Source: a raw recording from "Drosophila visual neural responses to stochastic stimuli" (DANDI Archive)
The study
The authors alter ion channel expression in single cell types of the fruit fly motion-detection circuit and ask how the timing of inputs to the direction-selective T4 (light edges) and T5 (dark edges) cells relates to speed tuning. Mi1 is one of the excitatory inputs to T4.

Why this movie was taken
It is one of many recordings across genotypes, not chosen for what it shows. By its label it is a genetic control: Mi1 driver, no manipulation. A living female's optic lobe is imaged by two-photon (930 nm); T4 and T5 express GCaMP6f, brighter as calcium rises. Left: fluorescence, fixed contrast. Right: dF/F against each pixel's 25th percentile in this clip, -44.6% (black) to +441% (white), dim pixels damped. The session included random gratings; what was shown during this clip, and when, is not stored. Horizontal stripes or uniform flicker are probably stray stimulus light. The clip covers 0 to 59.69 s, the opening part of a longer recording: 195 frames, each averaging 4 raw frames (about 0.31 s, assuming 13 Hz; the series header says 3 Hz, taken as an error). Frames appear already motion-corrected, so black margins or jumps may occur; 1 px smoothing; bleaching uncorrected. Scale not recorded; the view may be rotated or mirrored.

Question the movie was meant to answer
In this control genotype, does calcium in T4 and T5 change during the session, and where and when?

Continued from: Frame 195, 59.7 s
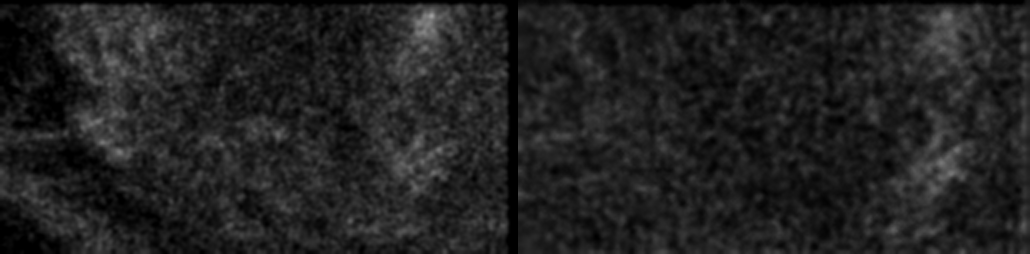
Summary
T4 and T5 compare differently timed inputs on their dendrites, so that motion in a preferred direction depolarizes them, calcium enters and GCaMP6f brightens; that mechanism is known from other work. Here activity comes as travelling waves separated by rest. A far-side region responds in the first 2.5 s, and a patch in it flashes again at 3.7 and 5.8 s. From 8.3 s the strand, border and far side rise. A wave then runs along the border from the strand side to the far margin (11.1 to 15 s), and a second follows the same path (23.4 to 25.5 s). The third (34.5 to 36.9 s) and fourth (46.8 to about 49 s) run the opposite way, and far-side processes respond again from 57.5 s to the end. The field is near rest at 26.2 and from 52.3 to 56.3 s, and nearly so at 45.5 s. The unlabelled space outside the tissue shows the stimulus light: it brightens from about 9 to 15 s, dims from 21 to 25 s, brightens from 34.5 to 38 s, dims from 47 to 50 s and starts to rise at the end. Waves come with brightening and dimming alternately. Sideways movement is mostly within a pixel or two (three at 48 s), far too little to produce them; axial movement was not measured directly.

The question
Yes. Calcium in T4 and T5 changes repeatedly, in regional waves and local transients rather than across the whole population at once. Sites rise in order and fade in place, typically halving within 0.3 to 0.5 s, while resting neuropil keeps its texture. Three control flies from the same dataset (one Mi1 driver, one CT1 driver, one slo transgene) show nearly the same light time course (correlation 0.80 to 0.94 with this movie). They also show bursts in the same windows, with travel reversing between the 24 s and the 34 and 47 s events, so the responses follow a shared stimulus rather than chance movement. The slow rise of the dim background between the waves is stray light, not calcium. The stimulus itself is not stored; moving edges are inferred. The movie cannot separate T4 from T5 directly or measure speed tuning.

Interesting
1. The first two waves use a strip along the neuropil border; the fourth, running the opposite way, uses a neighbouring strip just inside it, and the third overlaps both. Adjacent lobula plate layers tuned to opposite directions (PMC5582866) would explain this. Confidence is high that the direction reverses, moderate that these are layers. Moving edges in four directions, with layer landmarks labelled, would test it.

2. The separate neuropil beyond the dark gap responds strongly during both brightenings (11.4 to 12.6 and 35.4 to 38 s) but not during either dimming, although the main neuropil responds to both; a similarly placed neuropil does the same in another Mi1 control fly. It may hold T4 dendrites, which receive bright-edge input in the medulla, while the shared region holds T4 and T5 axons. It also rises at 31.4 to 33.5 s, before the light does. Confidence is moderate. T4-only and T5-only drivers would test it.

3. The strand-side group stays raised from about 8.3 to 23.7 s and again from 36.3 to about 44 s, even after stray light is subtracted, roughly while the scene is bright, whereas other groups flash for a second or less. Some cells may follow sustained light, or a lasting focal offset may add to it. Confidence is high that the difference is real, low for its cause. Steps of uniform light without motion would test it.

